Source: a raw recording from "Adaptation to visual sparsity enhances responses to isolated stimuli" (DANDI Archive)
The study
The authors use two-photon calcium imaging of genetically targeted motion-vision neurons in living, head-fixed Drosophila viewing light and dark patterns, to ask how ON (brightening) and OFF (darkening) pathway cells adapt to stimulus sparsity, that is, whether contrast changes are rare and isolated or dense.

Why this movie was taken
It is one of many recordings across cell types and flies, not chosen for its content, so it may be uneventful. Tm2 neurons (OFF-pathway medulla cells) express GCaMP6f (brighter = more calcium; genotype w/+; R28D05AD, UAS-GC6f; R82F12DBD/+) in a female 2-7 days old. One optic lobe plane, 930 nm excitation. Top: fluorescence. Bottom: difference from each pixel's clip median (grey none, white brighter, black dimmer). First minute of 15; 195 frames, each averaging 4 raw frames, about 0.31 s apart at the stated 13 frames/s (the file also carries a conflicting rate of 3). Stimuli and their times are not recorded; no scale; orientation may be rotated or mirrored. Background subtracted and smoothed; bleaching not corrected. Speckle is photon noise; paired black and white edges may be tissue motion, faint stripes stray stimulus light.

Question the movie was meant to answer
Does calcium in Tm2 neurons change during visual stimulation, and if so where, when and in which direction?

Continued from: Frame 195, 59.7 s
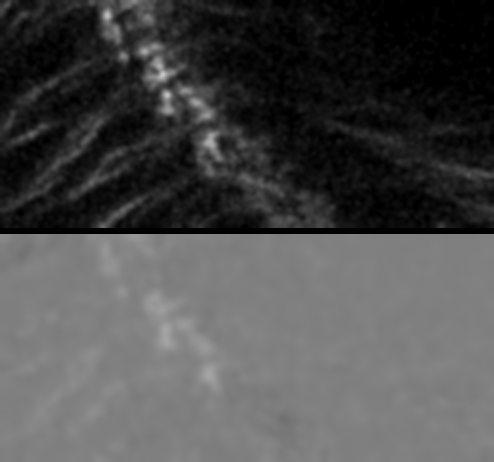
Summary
Tm2 neurons relay darkening to T5. From other work, light loss releases lamina L2 cells from histamine inhibition, and L2 excites Tm2. Here the labelled processes form a band of varicosities, probably lobula axon terminals, fed by roughly parallel axons. From 4.9 to 16.9 s, calcium fell and recovered across nearly the whole population seven times, about every 2 s, with some columns swinging more than others; the rhythm then stopped. Four strong waves followed. Calcium ran from the first end to the far end at about 27.4 to 28.3 s, in reverse at 38.8 to 40.0 s and 47.7 to 48.3 s, then in the original direction at 56.0 to 56.6 s. Each crossed the band in about 0.6 to 0.9 s, each group lost most of its calcium within about a second, and weaker local activity filled the gaps. Alternating light and dark would produce the rhythm, and adjacent retinotopic columns excited in turn by a moving dark edge or bar would produce the waves.

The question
Yes, most probably. Tm2 calcium changes strongly: shared falls of about 30 to 45% in the terminals during the early rhythm, and travelling increases to two to four times median in terminals and their axons. At 28.0 s central terminals are strongly active while the far end is below median; at 39.4 s the same terminals are active in the reverse wave while the first end is below median. Varicosities change in place, so tissue movement cannot explain the waves. Stimulus times are not in the file, but L3 neurons in another fly, over the same first minute, show the same seven falls within one sample and four waves with the same sequence of directions, near 27, 40, 47 and 57.5 s. A shared visual stimulus is therefore strongly supported, though its content is inferred, and adaptation to sparsity is untested. Durations depend on the assumed frame rate.

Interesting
First, calcium dips ahead of the strong waves in both directions. The dip often starts a second or more earlier and spans much of the band and its neurites, before deepening in each column just before it fires. A bright region preceding the dark one fits best, because Tm2 calcium falls to bright bars in other work (PMC8371135); surround inhibition could add to it. Dips behind the waves are later and patchier, at about 31 and 57.8 s. I am confident of the leading dip, less so of its cause. Isolated dark and bright bars, imaged with a voltage indicator, would separate these.

Second, the early shared falls suggest that resting Tm2 cells hold calcium that light can withdraw, perhaps through tonic L2 input. Confidence in visual drive is high, because L3 in another fly keeps the same rhythm, the image does not blur, and neurites fall more than far-side fibres; confidence in the L2 mechanism is moderate. Full-field flashes with L2 silenced would test it.

Third, axons activate in the same order as the terminals, and one side of the ring can respond without the other. The axons therefore probably keep retinotopic order, and several cells probably form the ring. Confidence is fairly high for the order, moderate for the ring. Sparse labelling with receptive-field mapping would test both.

